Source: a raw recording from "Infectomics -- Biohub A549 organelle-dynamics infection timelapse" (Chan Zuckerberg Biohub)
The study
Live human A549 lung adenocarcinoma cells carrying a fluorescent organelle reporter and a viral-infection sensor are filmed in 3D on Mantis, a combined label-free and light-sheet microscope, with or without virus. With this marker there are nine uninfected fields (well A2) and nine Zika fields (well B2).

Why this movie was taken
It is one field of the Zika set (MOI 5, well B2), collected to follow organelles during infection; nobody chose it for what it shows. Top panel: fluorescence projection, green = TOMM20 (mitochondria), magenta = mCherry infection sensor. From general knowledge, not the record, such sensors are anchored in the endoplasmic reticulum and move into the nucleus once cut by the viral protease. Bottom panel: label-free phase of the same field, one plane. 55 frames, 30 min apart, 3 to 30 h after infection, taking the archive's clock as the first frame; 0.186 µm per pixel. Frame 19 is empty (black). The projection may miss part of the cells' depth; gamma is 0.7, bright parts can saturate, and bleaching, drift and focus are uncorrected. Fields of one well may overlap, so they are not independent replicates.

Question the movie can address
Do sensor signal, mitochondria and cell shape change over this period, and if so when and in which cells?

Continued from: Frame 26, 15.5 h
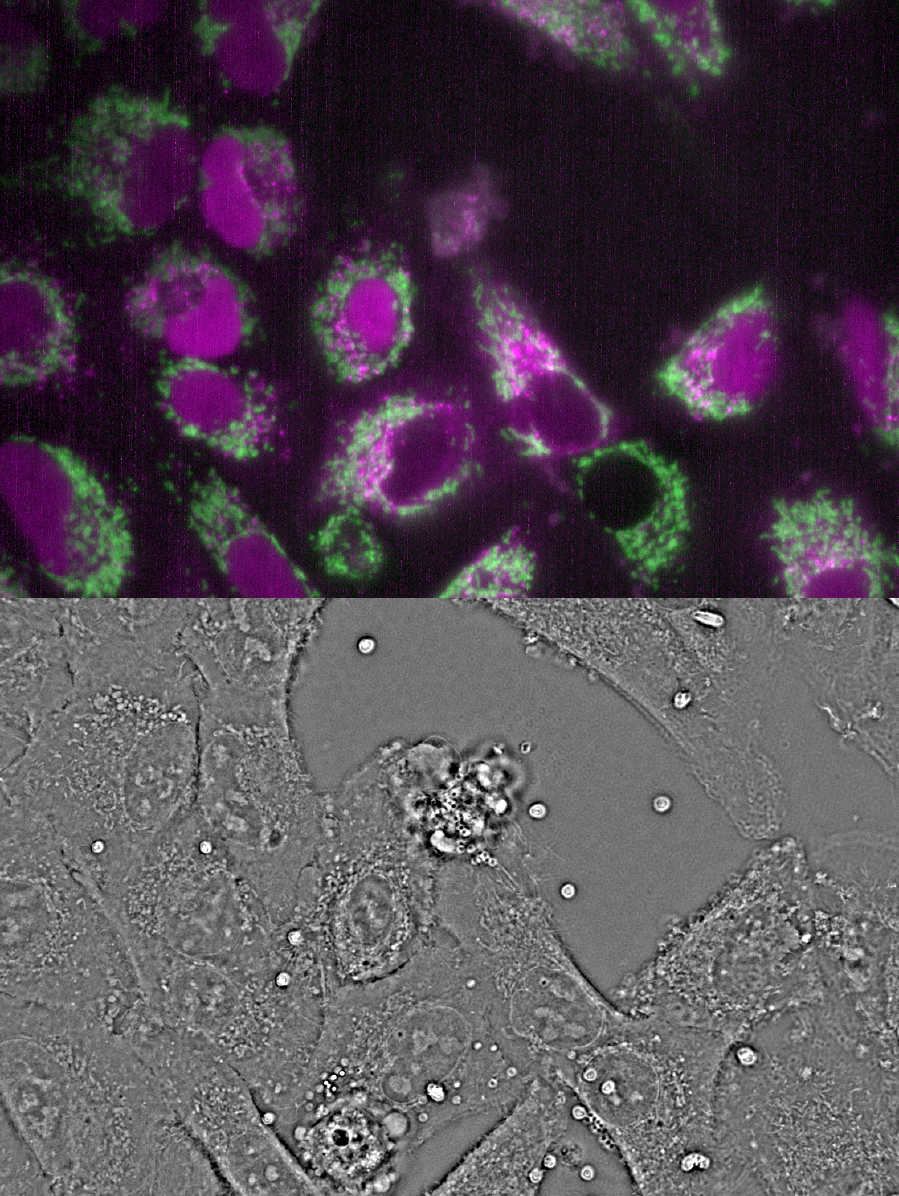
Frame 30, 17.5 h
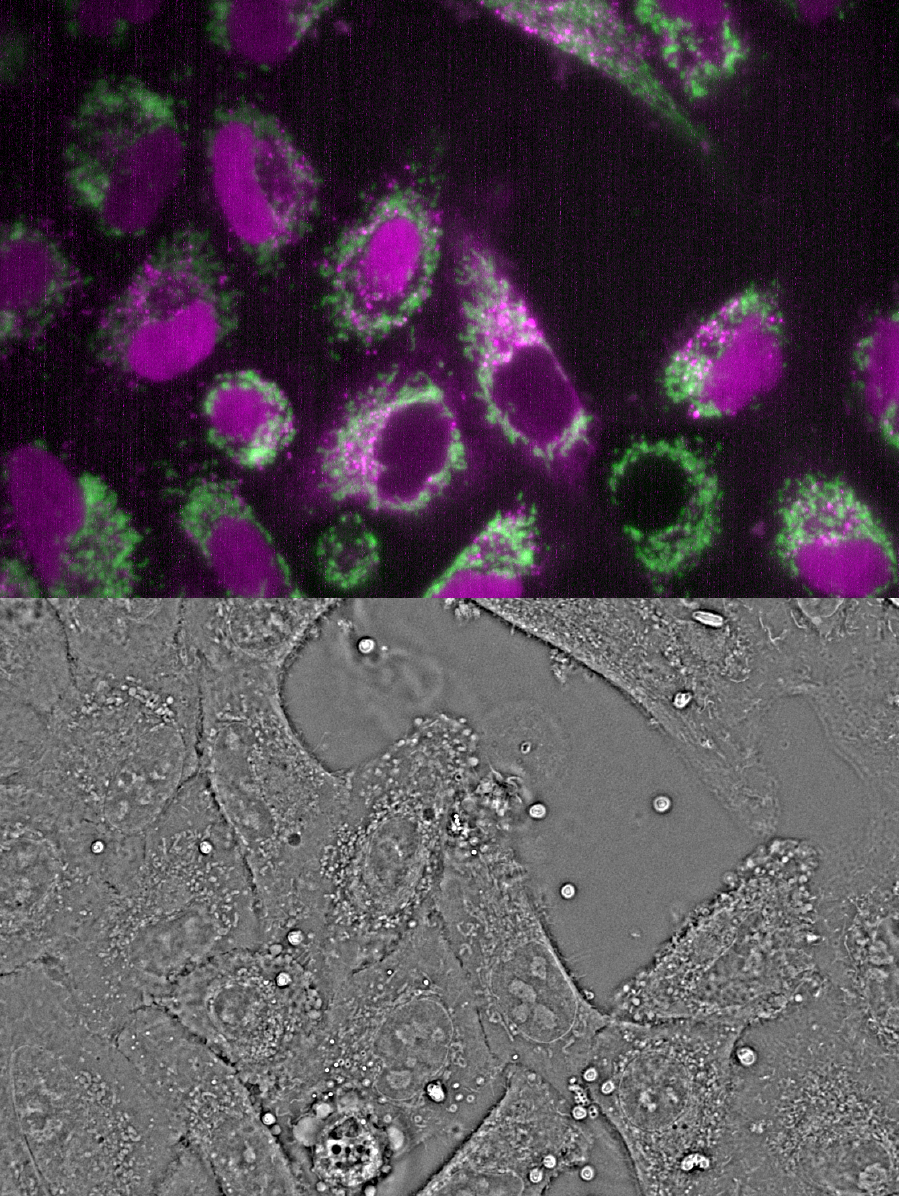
The second island cell now crawls into the space left by its dead neighbour. Its nucleus and surrounding mitochondria advance together behind the granular lamella, while the corpse largely disperses by 16.0 h and its sensor disappears. Bright nuclear sensor therefore does not prevent this cell from migrating; if it is infected, its motility and mitochondrial ring are still preserved.

The sheet cell below the two indented cells contracts between 15.5 and 16.0 h and stays compact through 17.5 h. Its mitochondria gather tightly around a smaller nucleus that keeps its sensor. That intact nucleus argues against mitosis past envelope breakdown; infection stress, early rounding or local tension could explain it. The two indented cells keep curved nuclei around sensor-bearing zones, although the lower zone's outline softens as its nucleus becomes bean-shaped.

The lower pair's nuclei still exclude most sensor, and the low expressor's stays dark. The blebbed round cell persists with punctate TOMM20 and little sensor, so its degeneration is slow. The cell above the gap sends mitochondria along its lengthening protrusion.

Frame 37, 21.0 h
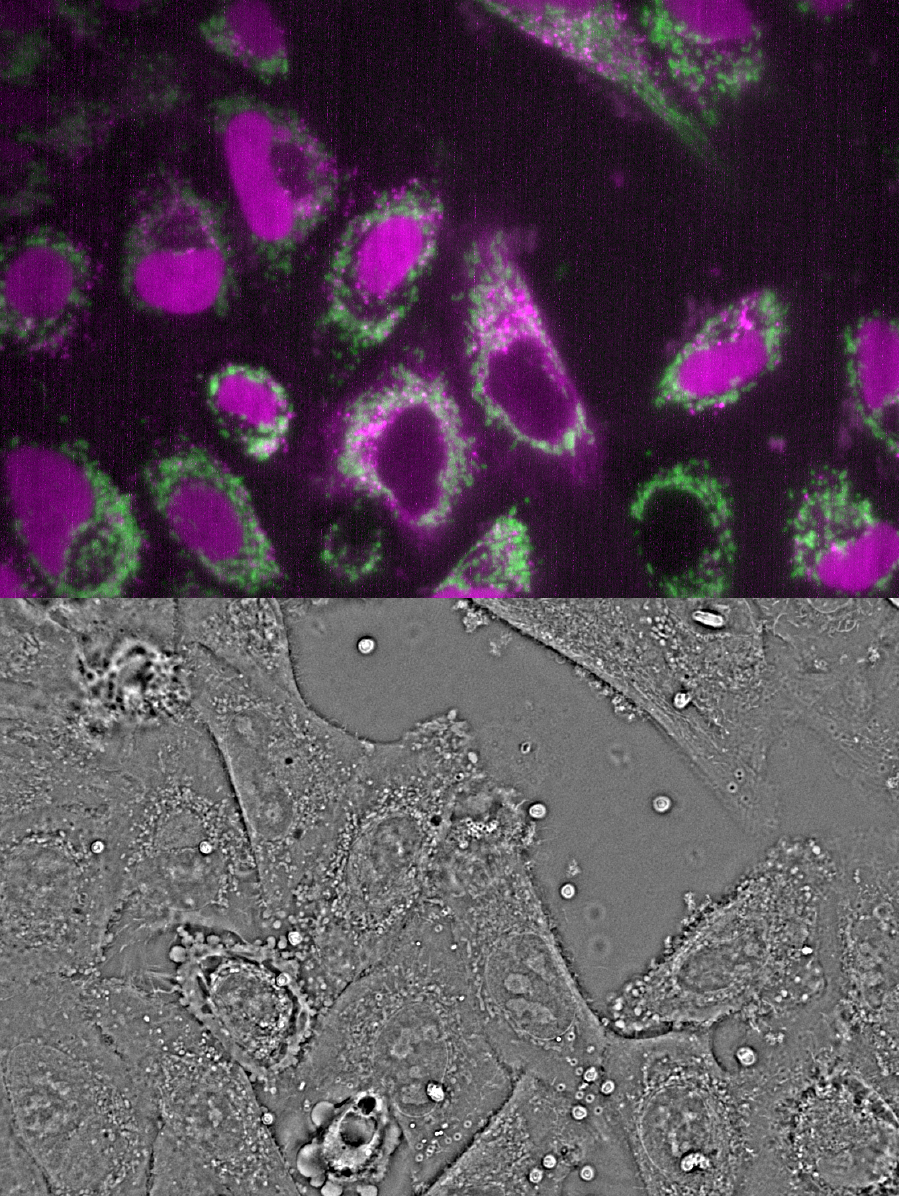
Cell loss now spreads into the sheet. The cell beside the two indented ones, away from the gap, is still flat at 19.5 h, but by 20.0 h a blebbed body sits nearby and its nuclear sensor is gone, leaving faint, blurred TOMM20. This probably reflects death and detachment within half an hour. Its nuclear sensor had been less than a third of its neighbours', so brightness alone does not predict which cell dies first. At the head of the gap another sensor-bearing cell rounds on retraction fibres at 18.5 h and is flat again with a nucleus by 20.0 h, probably after dividing, though it lies partly out of view.

The compact sheet cell declines more slowly. Its mitochondria become a sparser, more punctate ring, and by 21.0 h its blebbed margin has pulled away on retraction fibres. Its shrunken nucleus retains sensor, making mitotic rounding unlikely and early death more likely.

The two indented cells regain sharply bounded juxtanuclear zones, so the earlier softening was temporary. A similar round zone, ringed by mitochondria, dents a nucleus in the lower sheet, probably another replication compartment. The second island cell remains spread with bright nuclear sensor. The lower pair still exclude sensor from their nuclei, and the low expressor stays dark. The old blebbed cell collapses further and loses TOMM20.

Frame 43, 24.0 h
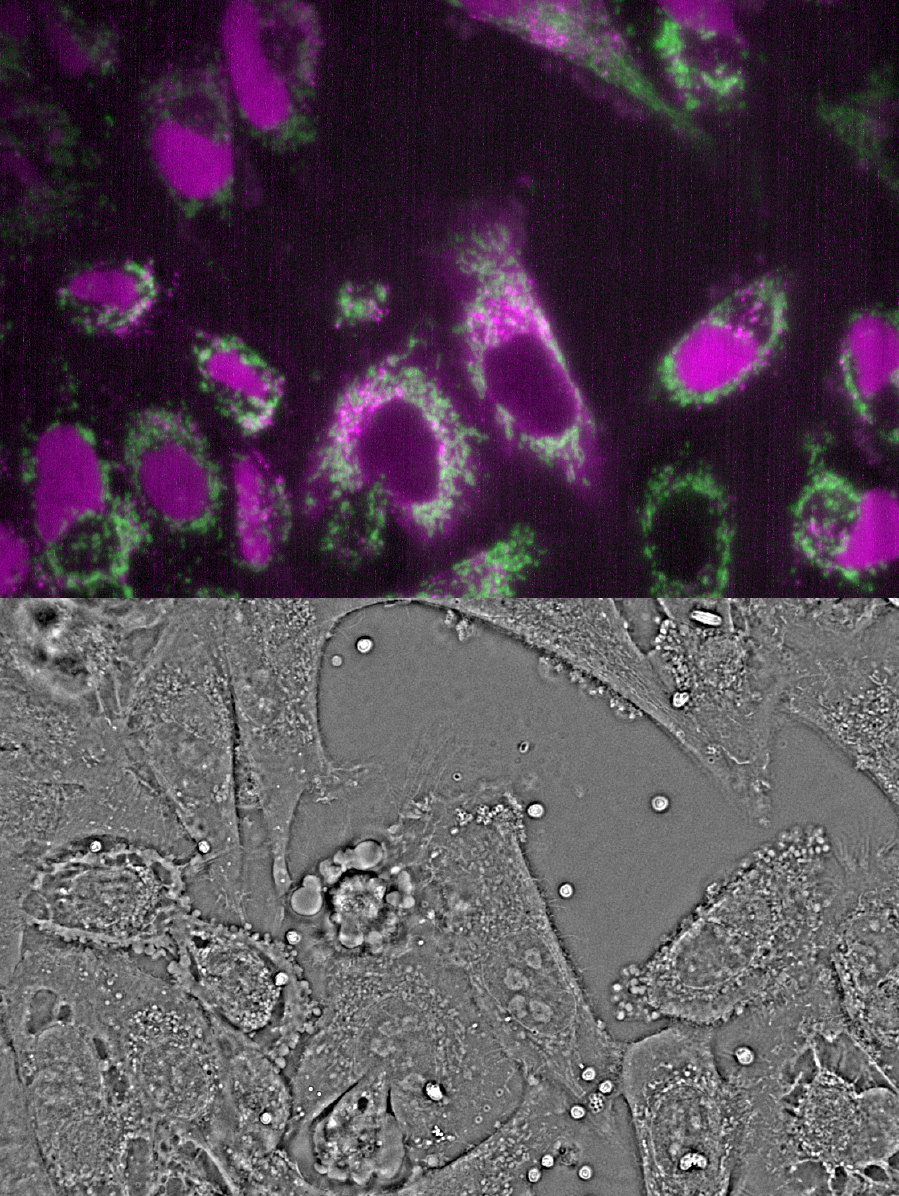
The second island cell, which had the strongest early nuclear sensor rise, now dies abruptly. It is still spread at 23.5 h, but by 24.0 h it is a round body with large blebs, its mitochondria are reduced to a small clump and its nuclear sensor is almost gone. Loss of soluble sensor this fast suggests membrane rupture during or soon after collapse. Infection is a plausible cause, but dimmer cells died earlier. The cell at the head of the gap, flat at 21.0 h, had already collapsed into refractile blebs by 21.5 h, losing its sensor-filled nucleus.

Other cells change slowly. The left-edge sheet cell contracts by 22.0 h, with mitochondria crowding around its smaller nucleus by 23 h. Its compact neighbour survives, but its sensor-filled nucleus keeps shrinking. Beyond the low expressor, a cell held on a scalloped, contracted margin sharpens a mitochondria-ringed zone beside its indented nucleus, probably another replication compartment.

The old blebbed cell flattens in outline while its TOMM20 stays low, near a fifth of its 10 h level; partial respreading or engulfment could explain the shape, and it shows no clear recovery. A sensor-positive body with little TOMM20, probably a cell, moves in beside it. The lower pair and low expressor keep dark nuclei.

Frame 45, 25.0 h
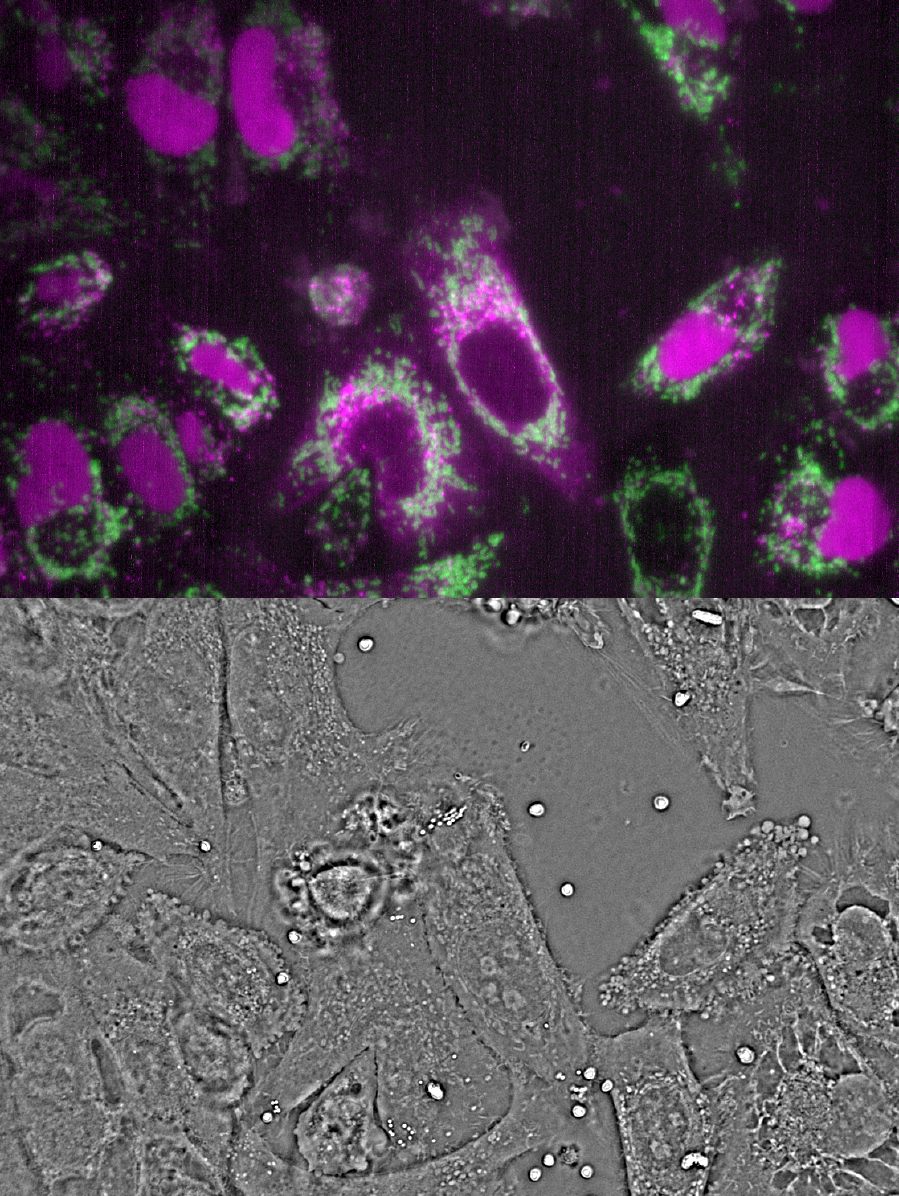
The cell above the gap abruptly gives up its hold on the open substrate. Its long, mitochondria-filled body lies along the gap at 24.0 h and has largely left the view by 24.5 h, leaving thin retraction fibres, with refractile, blebbed material at the border by 25.0 h. Loss of adhesion followed by contraction is likely; death or mitosis cannot be judged from what remains.

The dead second island cell replaces its large blebs with smaller bodies, while sensor and TOMM20 persist as mixed puncta and haze in its round core, so the corpse is not yet fully emptied.

The lower pair's left nucleus bends into a crescent around the old blebbed cell, which sits wedged into a notch in it. Outside pressure probably causes this indentation, so nuclear shape alone does not identify a replication compartment. Both of the pair's nuclei still exclude most sensor.

The two compact sheet cells lose their beaded margins and partly respread, so their edges can recover. The nucleus of the one beneath the former indented pair does not: it stays at less than half its size at 15.5 h, which suggests lasting damage or condensation rather than simple tension. The low expressor stays dark.

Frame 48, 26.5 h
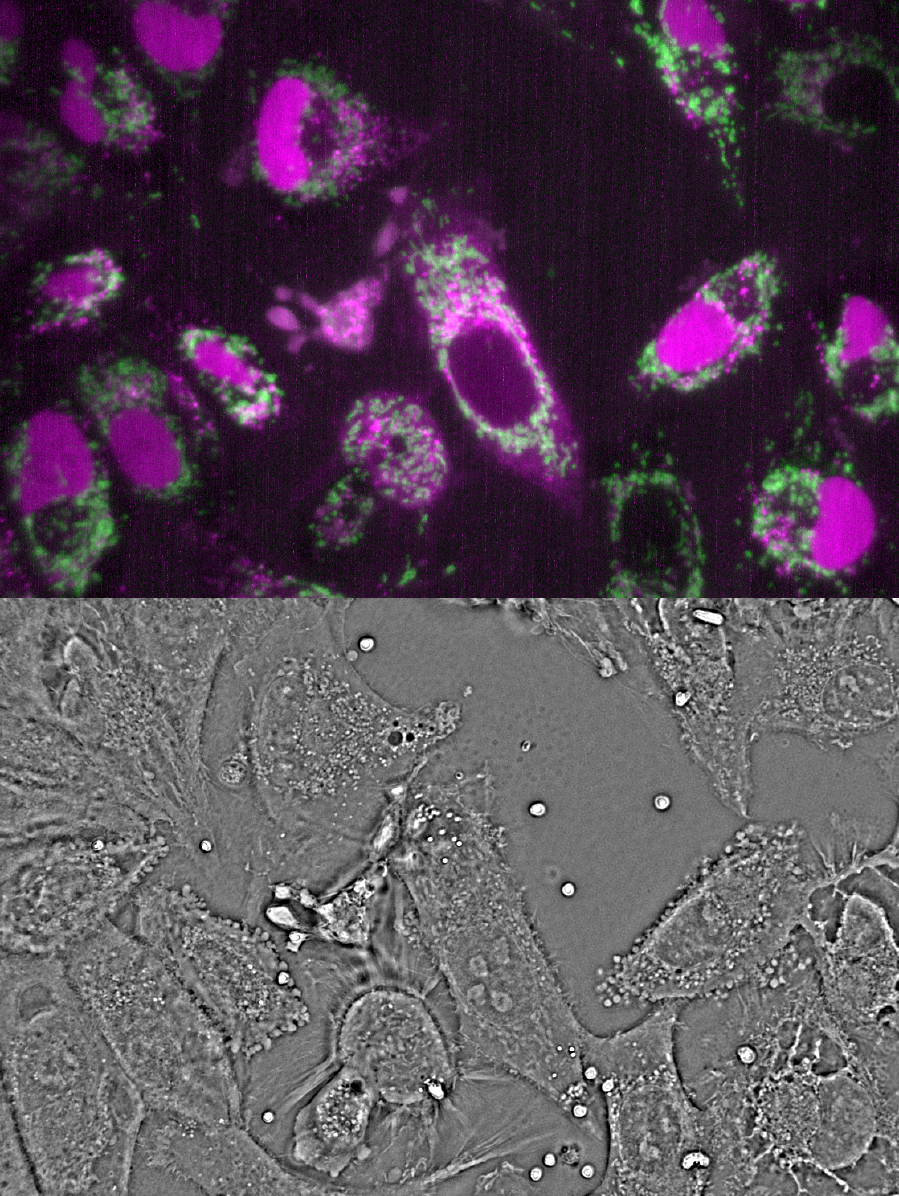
The left cell of the lower pair rounds up, probably entering mitosis. Its crescent nucleus persists at 26.0 h, but by 26.5 h the cell is a smooth dome on radiating retraction fibres. Its distinct nuclear space has gone, and mitochondrial fragments and sensor puncta spread throughout except for a small dark centre, perhaps chromosomes. The lack of blebs argues against the death seen earlier; daughters would confirm division. The old blebbed cell stays separate beside it, weakening the engulfment idea. The pair's right cell still excludes sensor from its nucleus.

The second island cell's corpse draws out into beaded, sensor-bearing strands by 26.0 h, then condenses into a refractile, lobed body with little distinct TOMM20, as expected in late apoptotic fragmentation.

The two indented sheet cells move apart. The one nearer the gap contracts and extends a vacuolated, sensor-bearing process while its nucleus remains curved around the juxtanuclear zone. The compact cells become beaded again, so their respreading was brief. The low expressor stays dark.

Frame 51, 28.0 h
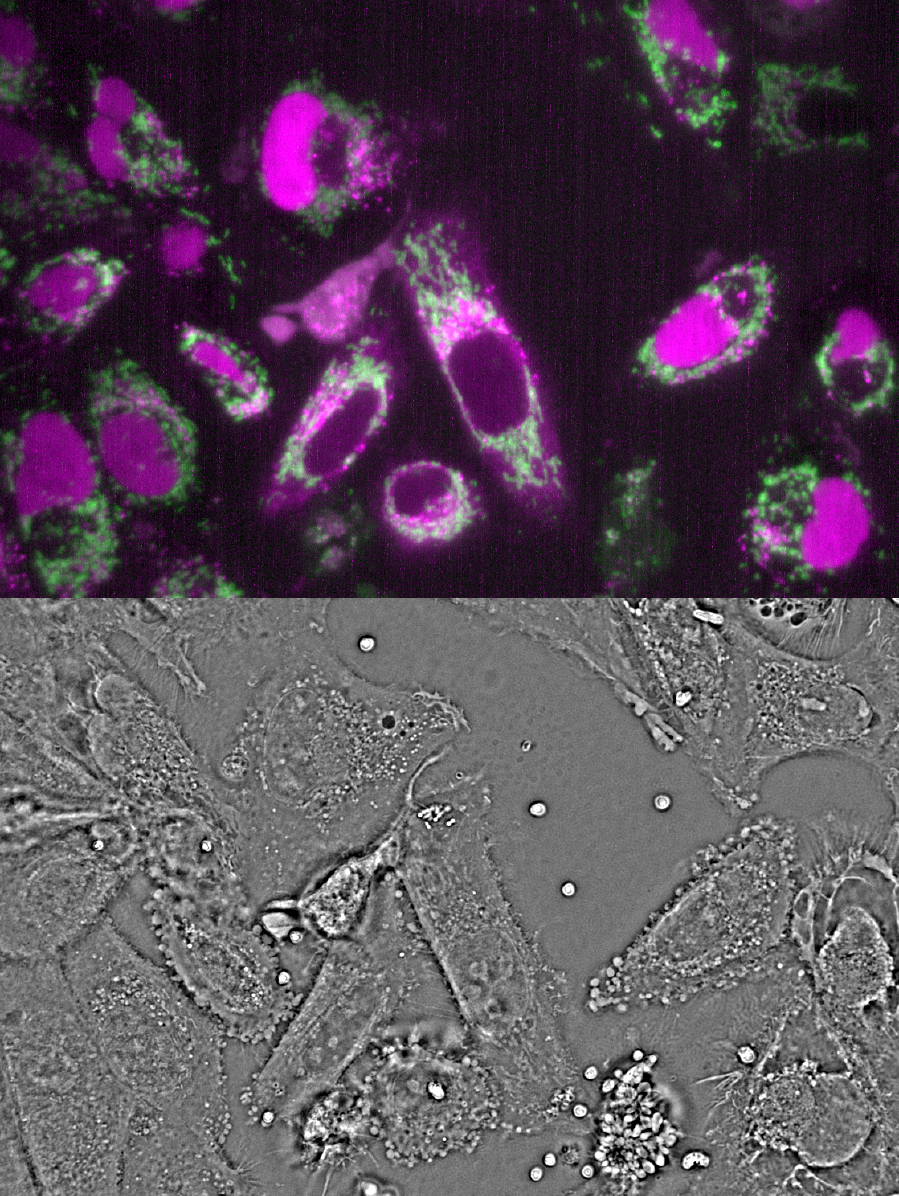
The left cell of the lower pair completes mitosis, confirming the earlier reading. By 27.0 h it has become two daughters with mitochondria partitioned between them; by 27.5–28.0 h both have rebuilt distinct nuclei. One elongates beside the undivided right cell, while the other stays compact and beaded. Their new nuclei are about as dim as their mother's, whereas the large cell's daughters refilled theirs to a bright level within an hour. Division alone therefore does not load the nucleus, which supports cleaved, importable sensor in the brighter cells and little cleavage in this lineage.

Two neighbours die. The low expressor is flat at 27.0 h but collapses into clustered blebs by 27.5 h, with TOMM20 reduced to haze and puncta. It never showed nuclear sensor, so it was either infected but unreported or killed by something else. The old blebbed cell swells into a smooth bleb by 27.0 h, then shrinks into a refractile clump, ending a long decline.

The spindle-shaped cell across the open area is one of the large cell's daughters. Its nucleus is now very bright, about six times its mother's 3 h level, and a mitochondria-ringed zone sharpens beside it; its sister's bright nucleus borders a similar zone. Both are probably replication compartments, so a cell can inherit the response through division and go on building it.

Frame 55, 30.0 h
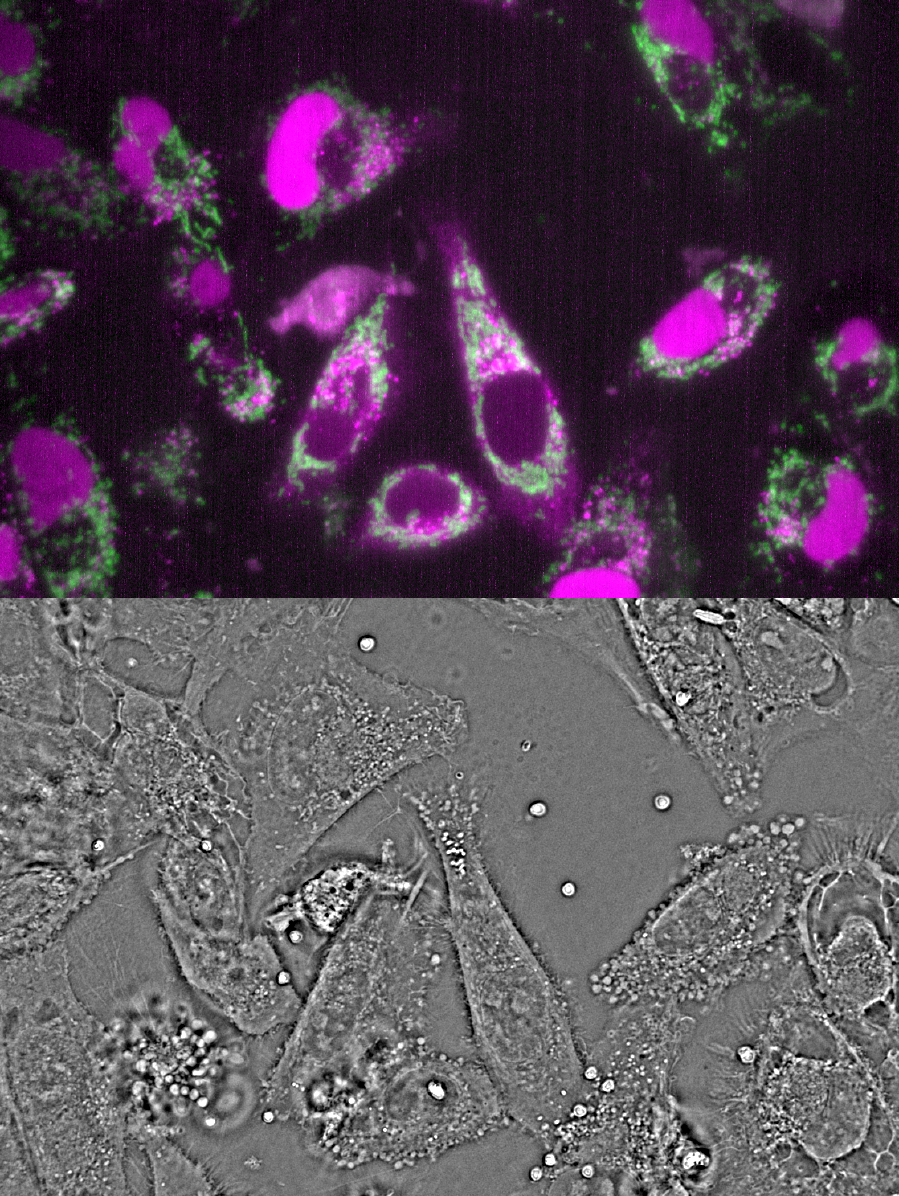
Cell death continues at the lower left: the broad sheet cell with moderate nuclear sensor is flat through 29.5 h, but by 30.0 h it is a cluster of blebs with scattered TOMM20 puncta and no nuclear sensor. This matches the earlier abrupt collapses. The beaded compact cell behaves differently. After a long shrinkage, its sensor-filled nucleus fades over about 28.5–29.5 h while punctate mitochondria remain and its margin smooths. Nuclear leakage or condensation is possible, but so is movement or reduced import.

A cell with very bright nuclear sensor crawls into the space beside the low expressor's corpse, which loses its TOMM20, so strong nuclear sensor remains compatible with motility.

The lower pair's lineage still largely excludes sensor. Haze over the two daughters' nuclei rises by about a quarter, too little to separate late cleavage from cytoplasm lying above. The undivided cell narrows and bundles its mitochondria, while the elongated daughter's nucleus shifts rearward as sensor puncta and mitochondria gather ahead of it, probably through polarisation, although early ER remodelling is possible. The sensor-filled, indented nuclei persist to 30 h, including both of the large cell's daughters, so probable infection does not lead to death on one schedule.

